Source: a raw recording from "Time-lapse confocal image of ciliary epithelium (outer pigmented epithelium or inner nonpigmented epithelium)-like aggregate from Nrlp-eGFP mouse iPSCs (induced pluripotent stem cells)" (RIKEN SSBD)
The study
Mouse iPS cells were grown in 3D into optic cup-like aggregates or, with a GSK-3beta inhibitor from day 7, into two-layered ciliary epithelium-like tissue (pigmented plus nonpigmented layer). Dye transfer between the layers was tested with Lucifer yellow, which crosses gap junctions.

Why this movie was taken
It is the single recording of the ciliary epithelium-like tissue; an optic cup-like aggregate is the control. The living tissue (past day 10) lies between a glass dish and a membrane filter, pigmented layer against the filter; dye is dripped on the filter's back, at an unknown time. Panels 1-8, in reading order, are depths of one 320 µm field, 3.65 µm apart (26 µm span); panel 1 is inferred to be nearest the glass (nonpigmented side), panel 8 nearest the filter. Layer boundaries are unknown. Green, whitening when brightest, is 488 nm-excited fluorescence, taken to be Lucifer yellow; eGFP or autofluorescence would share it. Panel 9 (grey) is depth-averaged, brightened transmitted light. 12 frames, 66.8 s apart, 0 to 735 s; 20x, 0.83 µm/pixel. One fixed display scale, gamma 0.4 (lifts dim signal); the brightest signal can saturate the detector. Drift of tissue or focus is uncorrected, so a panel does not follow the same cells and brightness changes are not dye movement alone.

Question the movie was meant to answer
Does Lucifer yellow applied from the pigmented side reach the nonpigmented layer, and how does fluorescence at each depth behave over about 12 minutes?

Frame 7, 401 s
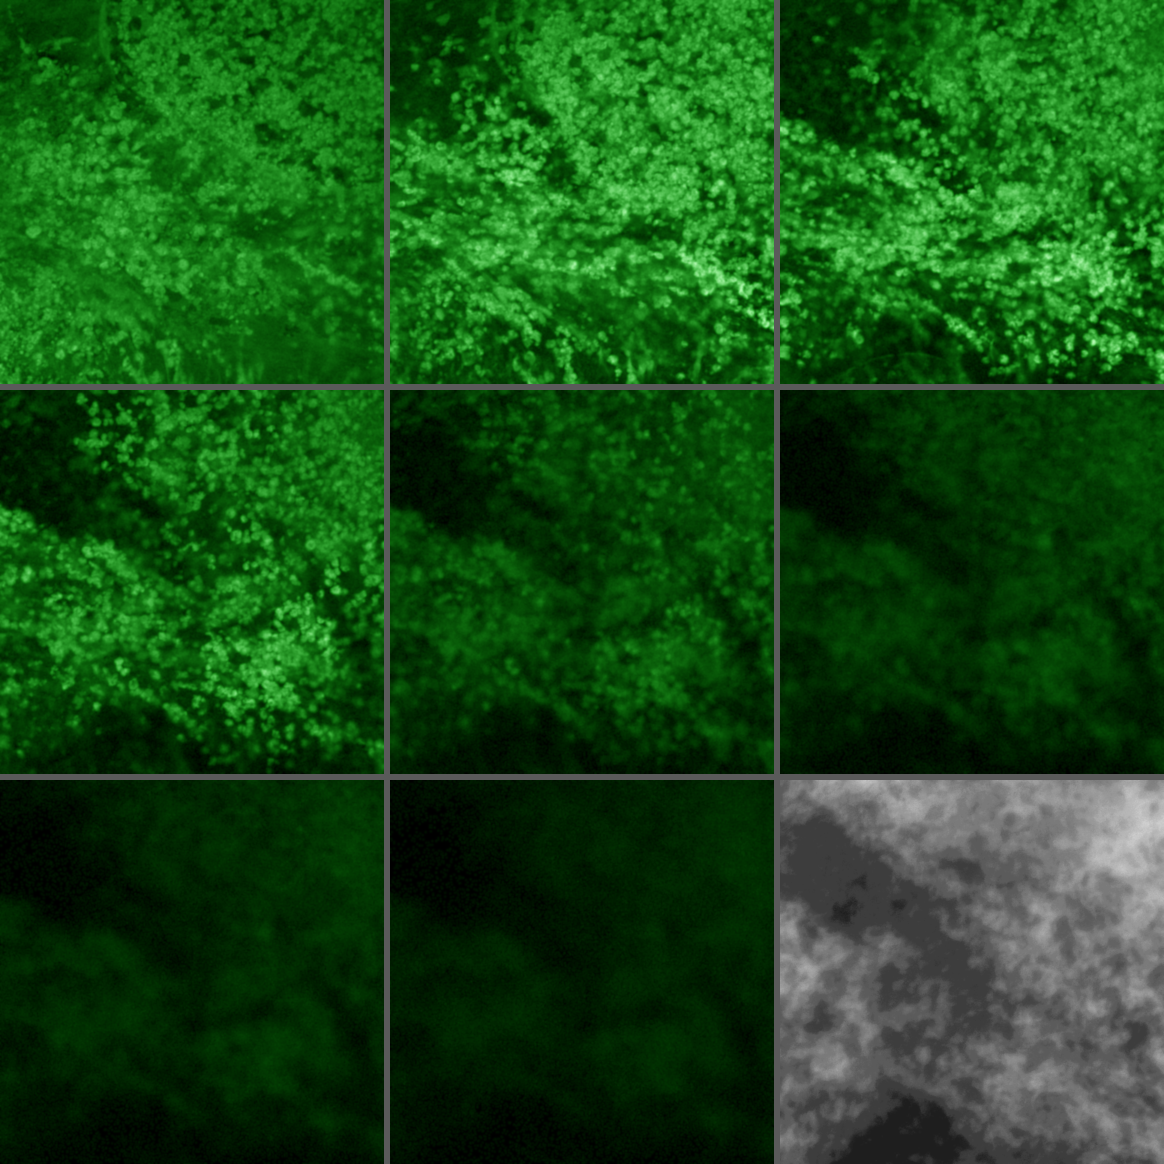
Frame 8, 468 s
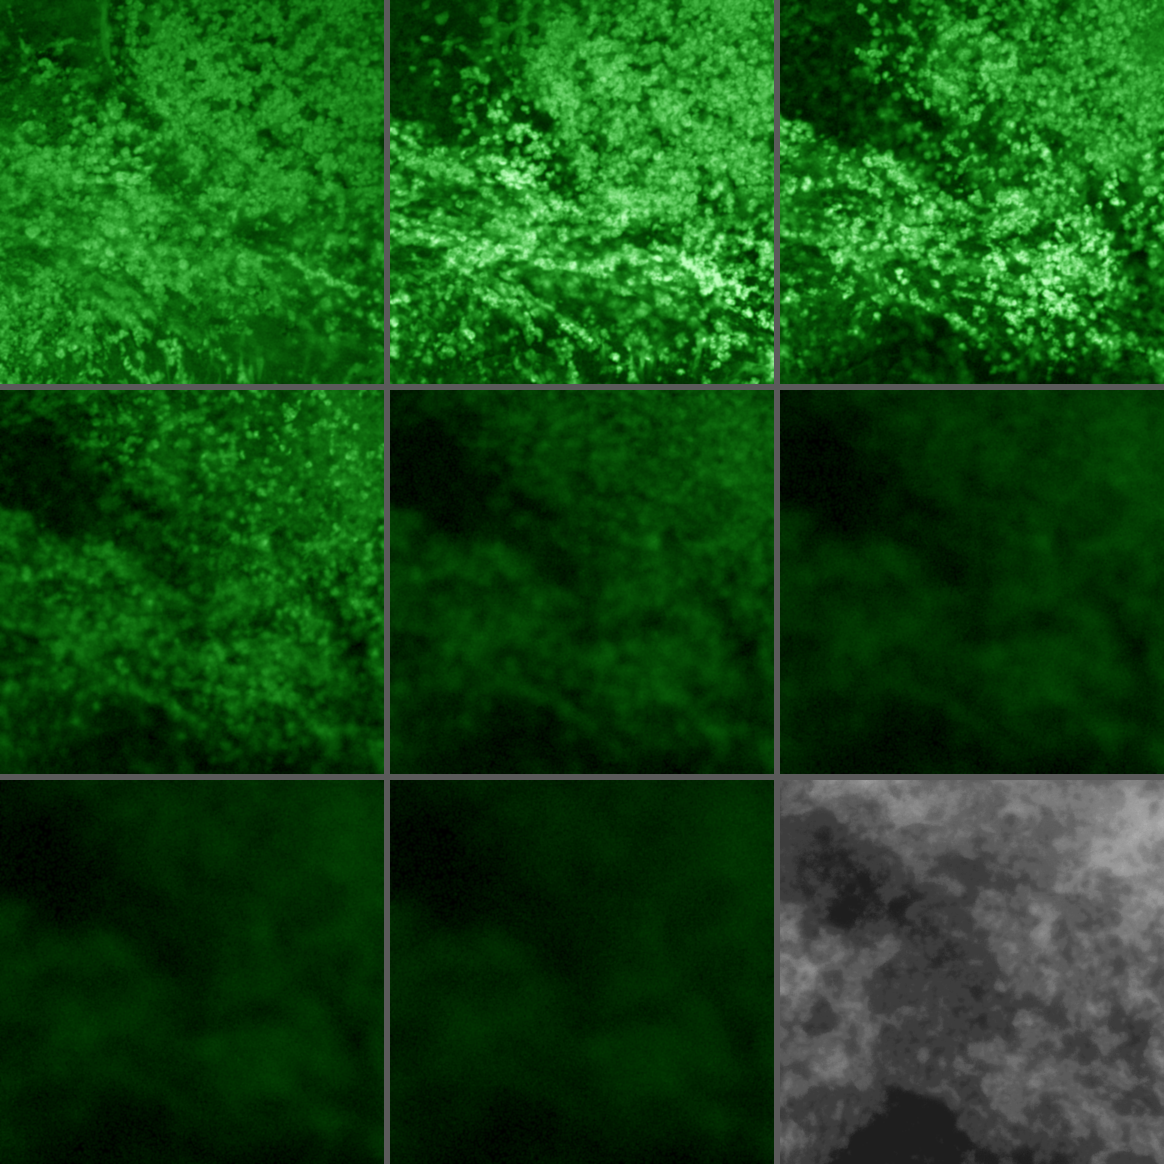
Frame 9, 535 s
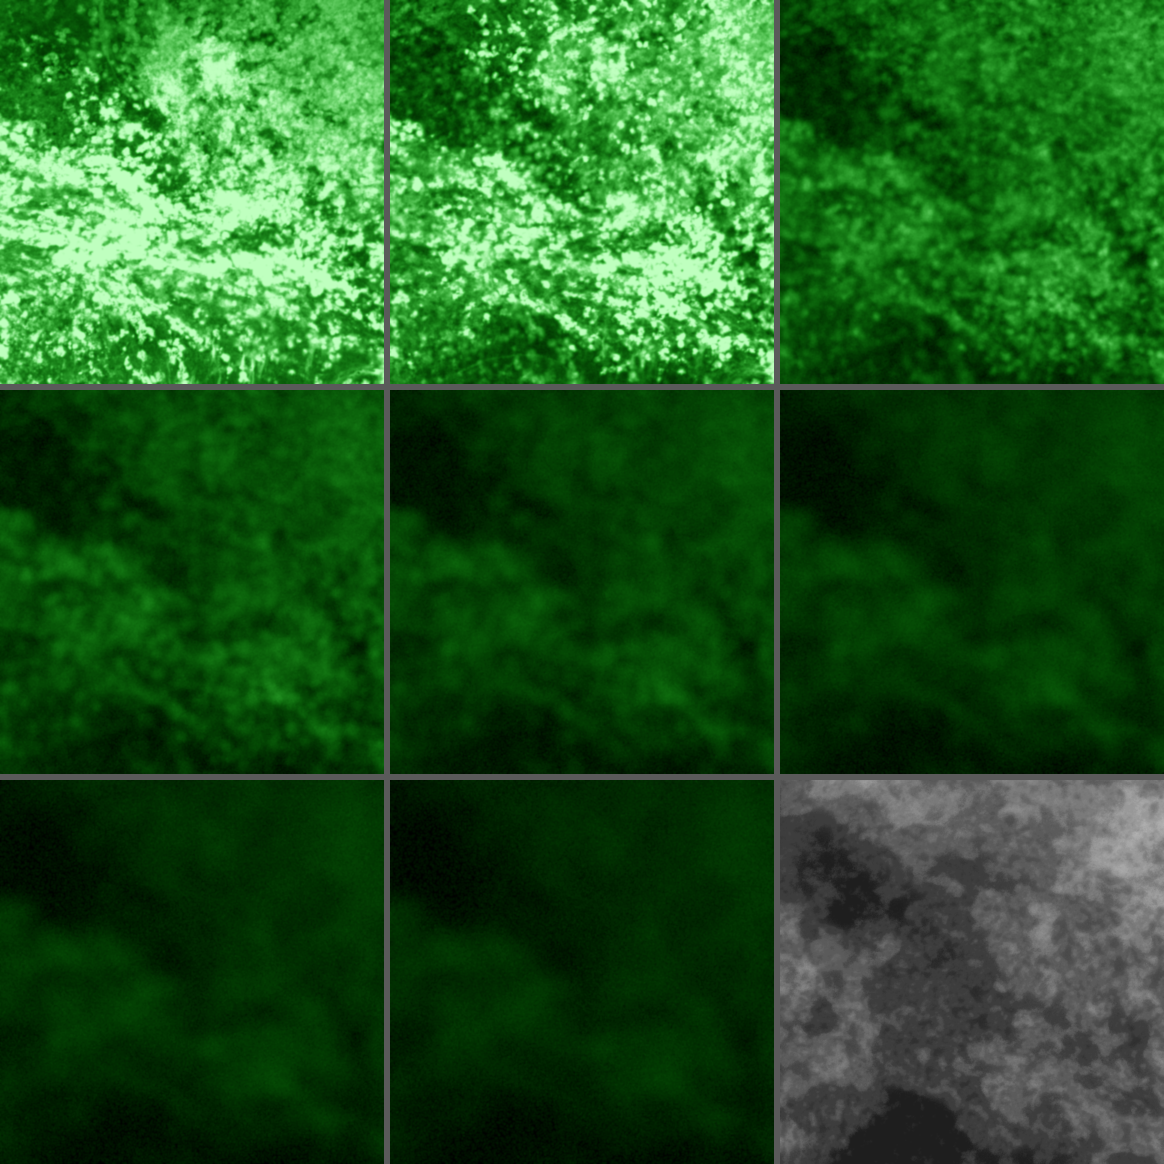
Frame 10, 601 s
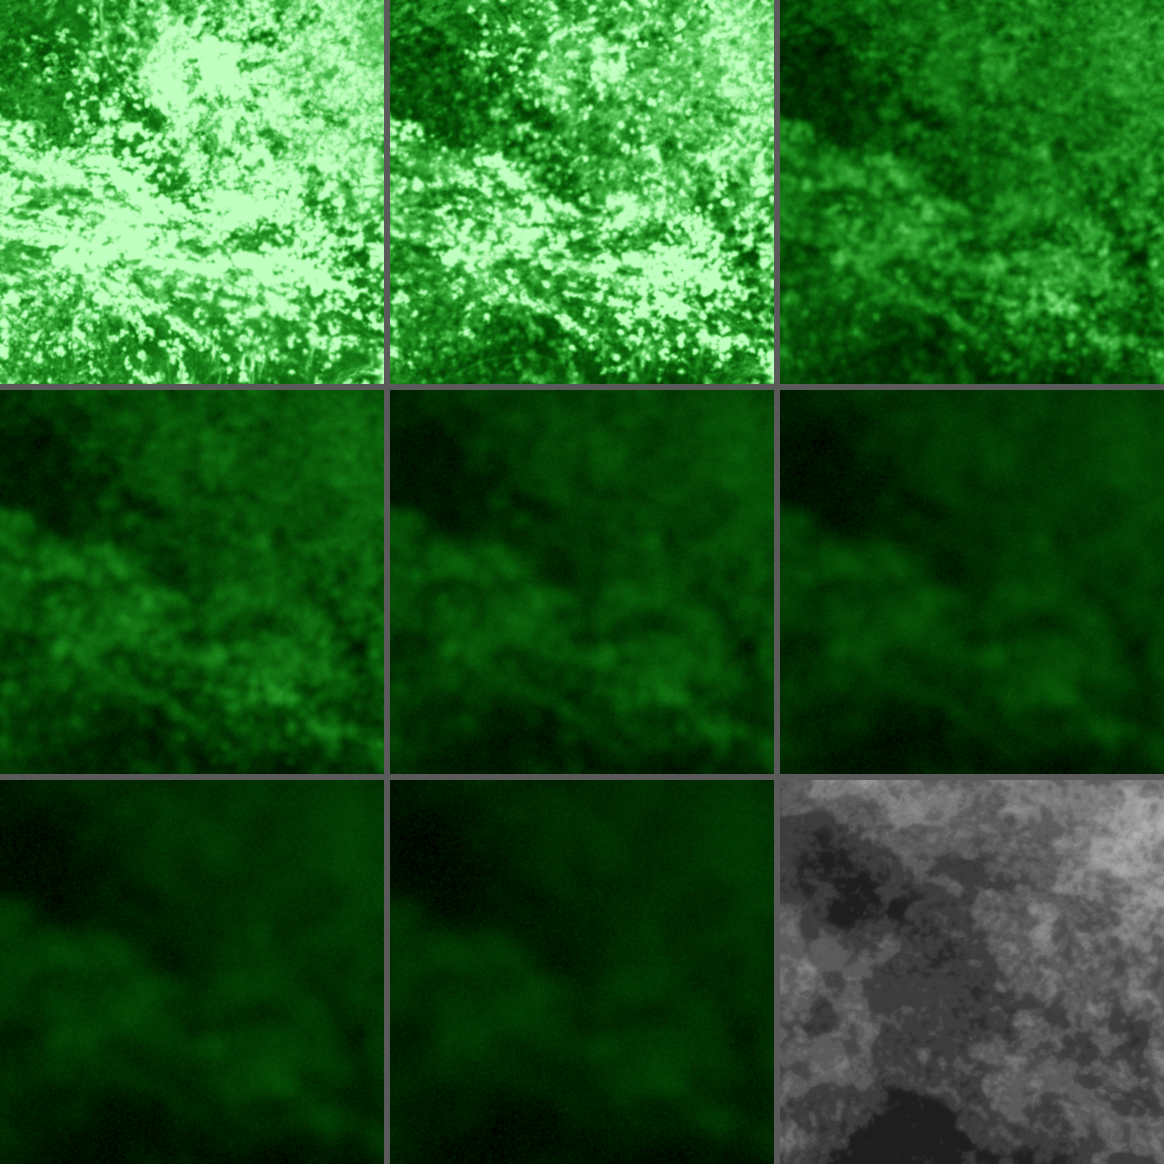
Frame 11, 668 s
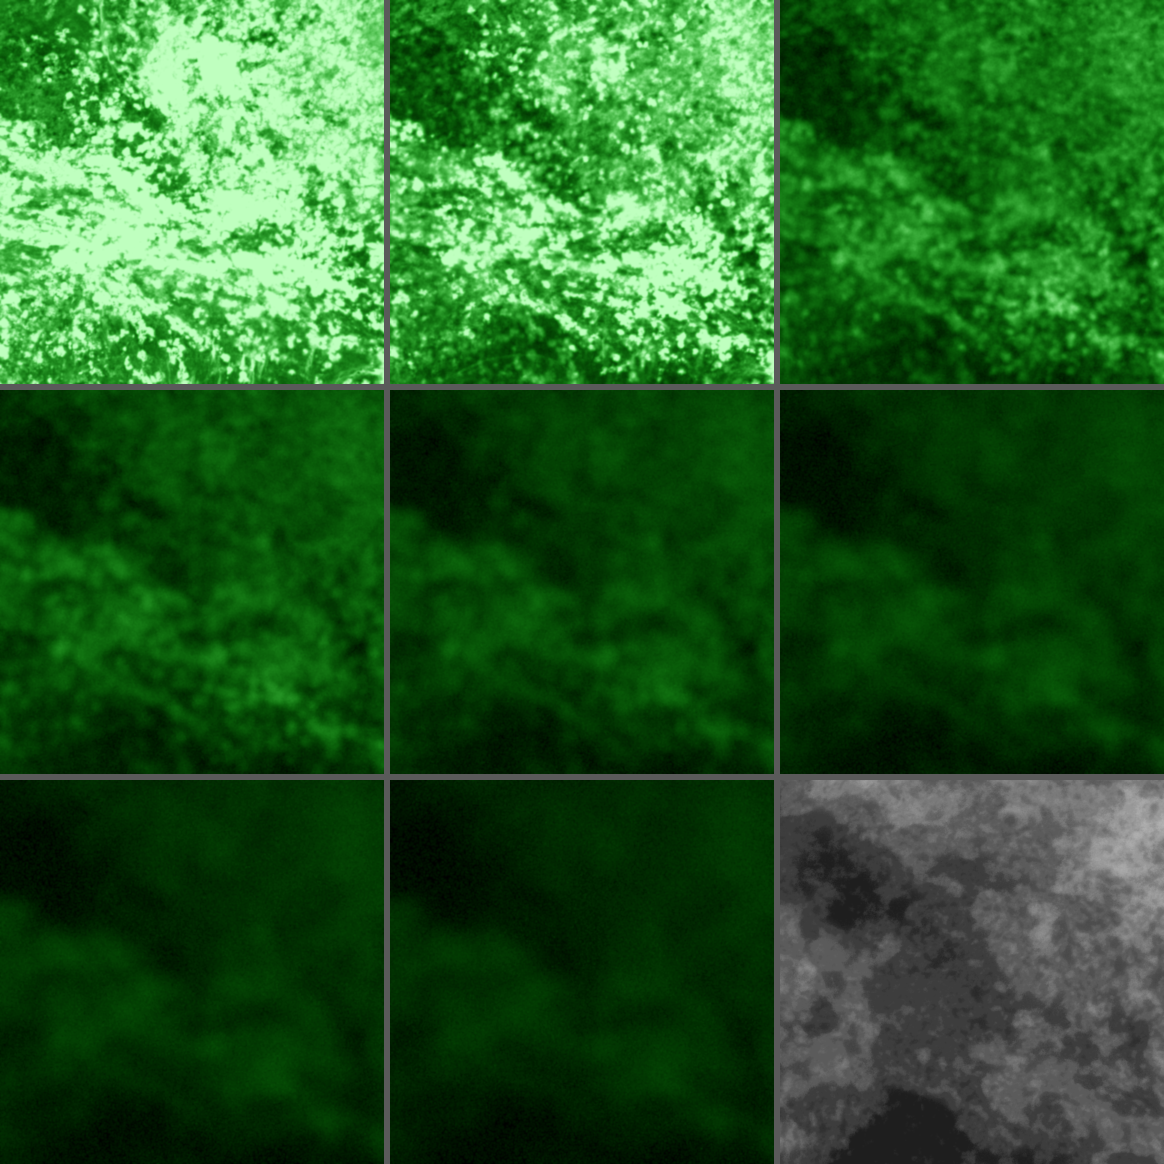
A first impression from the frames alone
Transmitted light falls first, filter-side haze rises next, and the dye surge on the glass side follows. Seen: at 468 s transmitted light drops by about 18% everywhere with its pattern kept. In that same stack the plane nearest the filter gains about a third as haze while planes 5-6 do not. The glass-side planes then double during the next stack. Inference: panel 9 is a depth average, so a drop partway through the 468 s stack should have left a further drop at 535 s, and none is seen. The optical change was therefore probably complete near the start of the 468 s stack, roughly a minute before the surge. Panel 8 is scanned last in that stack, only seconds before the surge. This is the only sign in the movie of a filter-to-glass order. One explanation is a second dose of dye or fluid above the filter that absorbs or refracts light, then reaches the tissue. If so, the lag measures how fast the preparation passes dye, which the early filling cannot because its start was missed.

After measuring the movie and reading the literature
Light dimmed about one scan before dye surge
In the one recording of lab-grown ciliary tissue, transmitted light fell evenly by 18% about one scan before the green signal suddenly at least doubled, but the filter-side glow thought to link them is largely explained by out-of-focus light, so the delay does not measure how fast dye crosses the tissue.

What would settle this is missing: transmitted light per depth, the pipetting log, idle time between stacks, and a dye-free dose. The case is one event in one of two movies.

The tissue is a two-layered ciliary epithelium-like sheet with dye applied behind a filter. The first reader saw transmitted light fall, haze rise near the filter, then glass-side cells surge, and asked whether the lag times dye passage.

The first sign is real. Light falls 18% from 401 to 468 s; the new image is the old one times 0.82 in 16 of 16 tiles. In an injected test, a single plane left at the old level would have shown at 535 s, and none did. The depth-averaged, coarsely graded panel cannot make such a lasting loss, but dating it within the stack assumes equal averaging. Liquid above the filter is an inference. The control shows a 12% fall with brightening at its start, without a lag; the main movie's own early brightening has no fall.

The second sign does not stand alone. Panel 8 gains 35%, but focus shifts up to one plane and its sharp detail drops. Blurring nearer planes predicts its brightness at 0.76 to 1.11 of observed-to-predicted, depending on the model. These models fail for the earlier frame, so a small true rise is not excluded. Panels 1-3 also rose 12-23% in that stack, which undermines panel 8 being first.

The third sign is real and caught in progress. In the first plane of the 535 s stack, brightness relative to the next stack climbs from 0.47 at the top lines to 0.88 at the bottom, from about 0.2-0.3 before. It does so in 4 of 4 column strips and 3 of 3 brightness classes, with focus unchanged. One-plane-matched gains are about 2 in 7 of 7 pairs, though deep pairs are mostly halo. Later planes do not extend the curve cleanly, so a slower rise follows. A line-locked, field-wide rise looks unlike gradual cell-to-cell filling. Doubled detector gain is excluded by an injected control; doubled laser power is disfavoured by steady transmitted light. Dye by any route, including round the edge, or another optical change remains.

So light loss preceded the surge by about one stack, if panels are in time order. Direction through the tissue, a second dose and a transit time are not shown.

The record does not report it, and the paper was not found. The nearest paper opened, on dye entering skin (PMC12736841), uses depth series but no such light clock; what is left as new is one experiment-specific timing event.

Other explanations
A. Second dose crossing the tissue (first reader). For: even TL loss then surge; control TL loss with brightening. Against: no independent filter-side signal; panels 1-3 already rising; abrupt field-wide rise; no log. About 12%.
B. Liquid above the filter, dye reaching cells round the edge or through tears. For: abrupt, field-wide. Against: edge not imaged. About 25%.
C. Operator refocusing or settings (drift stops at f9). Detector gain doubling is excluded: variance/mean stays about 0.016, whereas an injected doubling gives 0.034-0.039. Doubled laser power disagrees with steady TL at f8-f9, if TL uses that laser. Refocus alone does not explain 7 of 7 matched gains near 2 or the line-locked rise at fixed focus. About 20%.
D. TL change and surge unrelated (lamp, condenser, meniscus; separate dye arrival). About 33%.
E. Something else, about 10%.
For the haze only: panel 8 could hold the first moments of the surge (0-11% excess, up to 23% in dark areas). Focus drift as the cause of the TL drop is disfavoured: multiplicative, pattern kept, and no TL change when focus shifts again at f8-f9.

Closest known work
PMC12736841 (opened in passages), nearest: confocal depth series of dyes entering excised skin over 10-240 min. Same: depth-resolved fluorescence used to follow dye penetration. Differs: excised skin, slower, no TL timing in the passages read. PMC1559610 (opened in passages): Lucifer yellow injected into single tracheal cells, spread scored at 5 min. Same: dye and gap-junction question. Differs: lateral spread, no depth or TL. PMC4379090 (not opened; opening only): index mismatch broadens focus and lowers peak signal. Left as new: only that TL fell before a line-timed surge in this one recording, an experiment-specific event and not a biological finding.

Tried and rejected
Measurements against my reading: haze models are regime-dependent, over-predicting f7 (obs/pred 0.23-0.85) and, from planes 5-6 or 2-4 unshifted, f8 too (0.76-0.77; 11.2 predicted against 6.0); shifted models leave 0-11% excess in panel 8; the change map of panel 8 correlates poorly with changes in planes 1-4 (0.45 at best); whole-plane matching f7-f8 gives 0.83 and then 1.45-1.90 in 6 of 7 pairs, so brightening may have begun before 535 s, or the shift is over-corrected; panels 3-8 of f9 do not continue the panel 1 curve. Rejected as tools: sub-plane gains for deep planes (stationary pairs return false gains 1.2-1.8); row gradients in f2-f8 (drift). No single line step in panels 6-8 of f8. No repeated frames. Data processing: TL has about 1-6 grey levels and is depth-averaged, so its within-stack timing is inferred; averaging could not create an 18% loss kept for five frames. Display gamma was inverted as (value/255)^2.5, inferred; smoothing and downsizing cannot create the surge, while saturation hides its size in panels 1-2.

